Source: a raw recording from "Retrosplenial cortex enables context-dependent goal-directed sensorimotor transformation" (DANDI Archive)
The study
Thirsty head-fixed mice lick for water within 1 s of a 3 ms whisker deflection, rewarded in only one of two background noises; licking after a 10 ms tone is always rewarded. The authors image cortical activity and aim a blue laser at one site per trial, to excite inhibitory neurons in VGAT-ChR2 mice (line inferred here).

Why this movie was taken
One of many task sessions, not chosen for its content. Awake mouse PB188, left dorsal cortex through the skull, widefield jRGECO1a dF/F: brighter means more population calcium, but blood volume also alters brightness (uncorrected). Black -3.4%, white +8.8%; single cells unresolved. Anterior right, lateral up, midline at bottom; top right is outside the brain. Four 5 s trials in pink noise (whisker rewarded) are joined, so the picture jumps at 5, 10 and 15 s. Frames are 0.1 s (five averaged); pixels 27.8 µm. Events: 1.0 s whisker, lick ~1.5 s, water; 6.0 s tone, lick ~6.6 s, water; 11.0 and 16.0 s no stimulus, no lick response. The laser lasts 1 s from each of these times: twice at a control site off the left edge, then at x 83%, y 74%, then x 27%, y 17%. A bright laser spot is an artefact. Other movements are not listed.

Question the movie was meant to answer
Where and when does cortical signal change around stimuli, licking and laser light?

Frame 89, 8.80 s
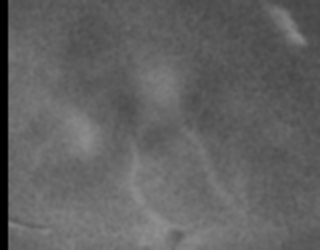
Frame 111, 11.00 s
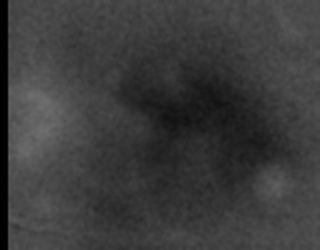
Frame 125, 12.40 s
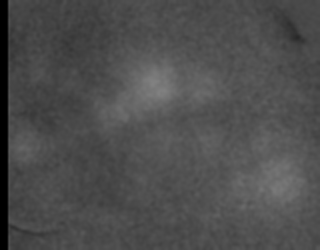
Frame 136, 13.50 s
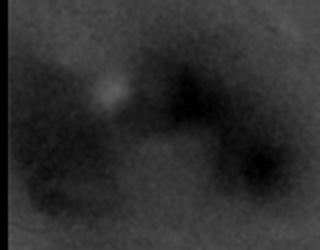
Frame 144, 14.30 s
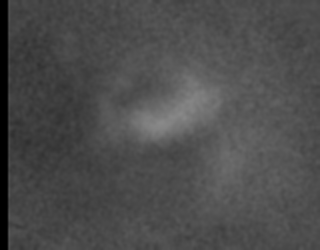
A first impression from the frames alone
The same face-cortex zone is both a repeated burst site and a spared island inside troughs. Seen: foci fall in nearly the same zone at 9.00, 10.80, 12.50, 15.30 and 19.70 s. A small relatively raised island sits there or just anterior at 11.30, 11.90 and 19.90 s while surrounding cortex is low. The islands are relative, and some are only near baseline. Inference: this could be a locally excitable or strongly thalamus-driven hub that resists collective pauses and helps restart them, or an area receiving continuous face movement. Uneven indicator expression could amplify its apparent changes.

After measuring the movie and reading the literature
Busy face-cortex patch is rarely a spared island
A small patch of mouse face-touch cortex lights up again and again, but no more than its large overall fluctuations predict, and it stayed clearly brighter than its surroundings in only 10 of 89 frames when that cortex went dark.

The tests that matter most came out against the hub idea or could not be run: trough survival and restart were against; face video, thalamic recording, silencing and an expression image were unavailable.

What is seen: in an awake mouse, one small patch of face-touch cortex keeps lighting up. All five named foci lie within about 0.3 mm of one point, and 18 of 89 focal events in the clip peak there, against 1.6 expected from area. Clustering recurs in 4 of 4 other calcium movies, two mice in all, and is absent in one tdTomato movie.

What fails is the spared island. Across five calcium movies the ring around the patch fell below -1% in 89 frames; the patch was clearly raised in 10, clearly lower in 28, and similar in 51. Counting separate troughs, it was above the ring in 17 of 38 and below in 21; in the main movie alone it was above in 5 of 8, which speaks against any claim that it is always deeper. Troughs without on-brain laser give the same picture. Of the named islands, 11.3 s is 0.7 mm away, 19.9 s is the tail of a burst, and only 11.9 s is a clear local rise inside a trough.

Is the patch a special burst source? The first reader said that variance normalisation could refute it. After scaling, the patch falls to the 30th percentile. Surrogate movies with the same covariance but scrambled timing give as many patch foci or more in four of five movies, with a non-significant excess in the fifth. They also give more raised trough frames in the main movie than observed, and the same share of restarts: the patch was brightest in 4 of 16 same-mouse exits. It does not lead its surround at this sampling. The surrogates are not perfect: real movies have more foci overall in 5 of 5, so cortex is more focal than the model, only not at this patch.

Best account, about 80%: a high-amplitude piece of face somatosensory cortex. Why it varies so much is untested; face movement is plausible and expression may add. Per-pixel baseline subtraction could offset island contrast slightly but not create the foci.

The nearest opened paper, PMC5328594, already describes recurring spontaneous motifs in mapped sensorimotor cortex. The source paper passages read give averages and seed correlations, not this. What is new is only this patch's counts in a few clips, and they make it ordinary.

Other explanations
1. Excitable hub that resists pauses and restarts activity: about 4%. Tests needed: trough survival, restart position, lead over surround, local silencing and thalamic recording. Survival came out against (10 of 89 raised). Restart: at same-mouse trough exits the brightest S1 point is within 15 px of the zone in 4 of 16 (0 of 5 in the main movie); surrogate fractions by movie are 0.30, 0.13 and 0.25, so 4 of 16 is as expected. It does exceed an area-only share of about 4%. In movie 093 it is 3 of 7 against 0.25, few cases. The zone was in the lowest 10% of S1 in 4 of 16. No lead at 0.1-0.15 s sampling. Silencing and thalamus cannot be tested here.
2. Face movement drives the variance: plausible, perhaps 60% as a contributor; untested, as no face video is supplied.
3. Uneven expression or optics: perhaps 25% as a contributor; clustering vanishes on scaling, dF/F partly corrects for it, but no baseline image is available.
4. Blood, motion or stray light as the whole cause of foci: under 5%; tdTomato zone contrast SD 0.14% against 0.67%, no zone foci, but one mouse only. Blood may add to slow troughs.
5. Laser effects: troughs without on-brain laser give the same answer (main 2 raised, 3 lower of 12; movie 093, no laser, 4 raised, 9 lower of 24). A remote laser contribution to the single 11.9 s island is not excluded.

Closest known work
Nearest opened: PMC5328594 (passages): widefield calcium imaging in awake and anaesthetised mice, recurrent spontaneous cortical motifs mapped to sensorimotor areas with named nose and mouth S1. Same: recurring local spontaneous activity. Differs: spike-triggered averages, no trough-sparing test. Left as new: only the count of one patch's bursts and trough behaviour in these clips.
PMC7026117 (opened): spontaneous regional depolarisations in somatosensory areas; voltage dye, limb and barrel regions, stress.
PMC6892606 (opened): inhibition spreads beyond the light and is followed by rebound; relevant to laser-trial troughs; spikes, no islands.
PMC10015011 (abstract opening only): more local wave events in awake mouse cortex.
PMC12779545 (abstract only): stronger movement signals near the motor periphery; general lead for rival 2.

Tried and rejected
Area-only chance was too weak because variance is uneven; replaced by variance scaling and phase-randomised surrogates for foci, trough survival and restart position. The first foci count contained left-edge filter artefacts; margins were cropped in checks. Thresholds of -0.5 and -1.5% and laser/no-laser splits did not reveal sparing. I first said the patch is more often deeper than its surround; by epoch that is nearly even, so the claim is narrowed to no sparing. The trough test detects raised cases: it flags frames 119, 120, 131 and 200. tdTomato zone-above-ring frames (11 of 16) had no zone foci and look like smooth shading (inference). Main trough-map zone contrast -0.06, 48th percentile; 069, with 3 trough frames, +0.08, 71st.
Processing: the zone was chosen from the main movie's bursts, so its counts there are biased upward; other movies are the independent test. Subtracting each pixel's 25th percentile sets the zero separately per pixel and could shift island contrast by a constant; it cannot make moving or changing foci. Five- or fifteen-frame averaging hides leads under 0.1 s. Display clipping hides the trough floor. Trial joins were respected in surrogates and lags. Surrogate frames and trough frames are not independent samples.

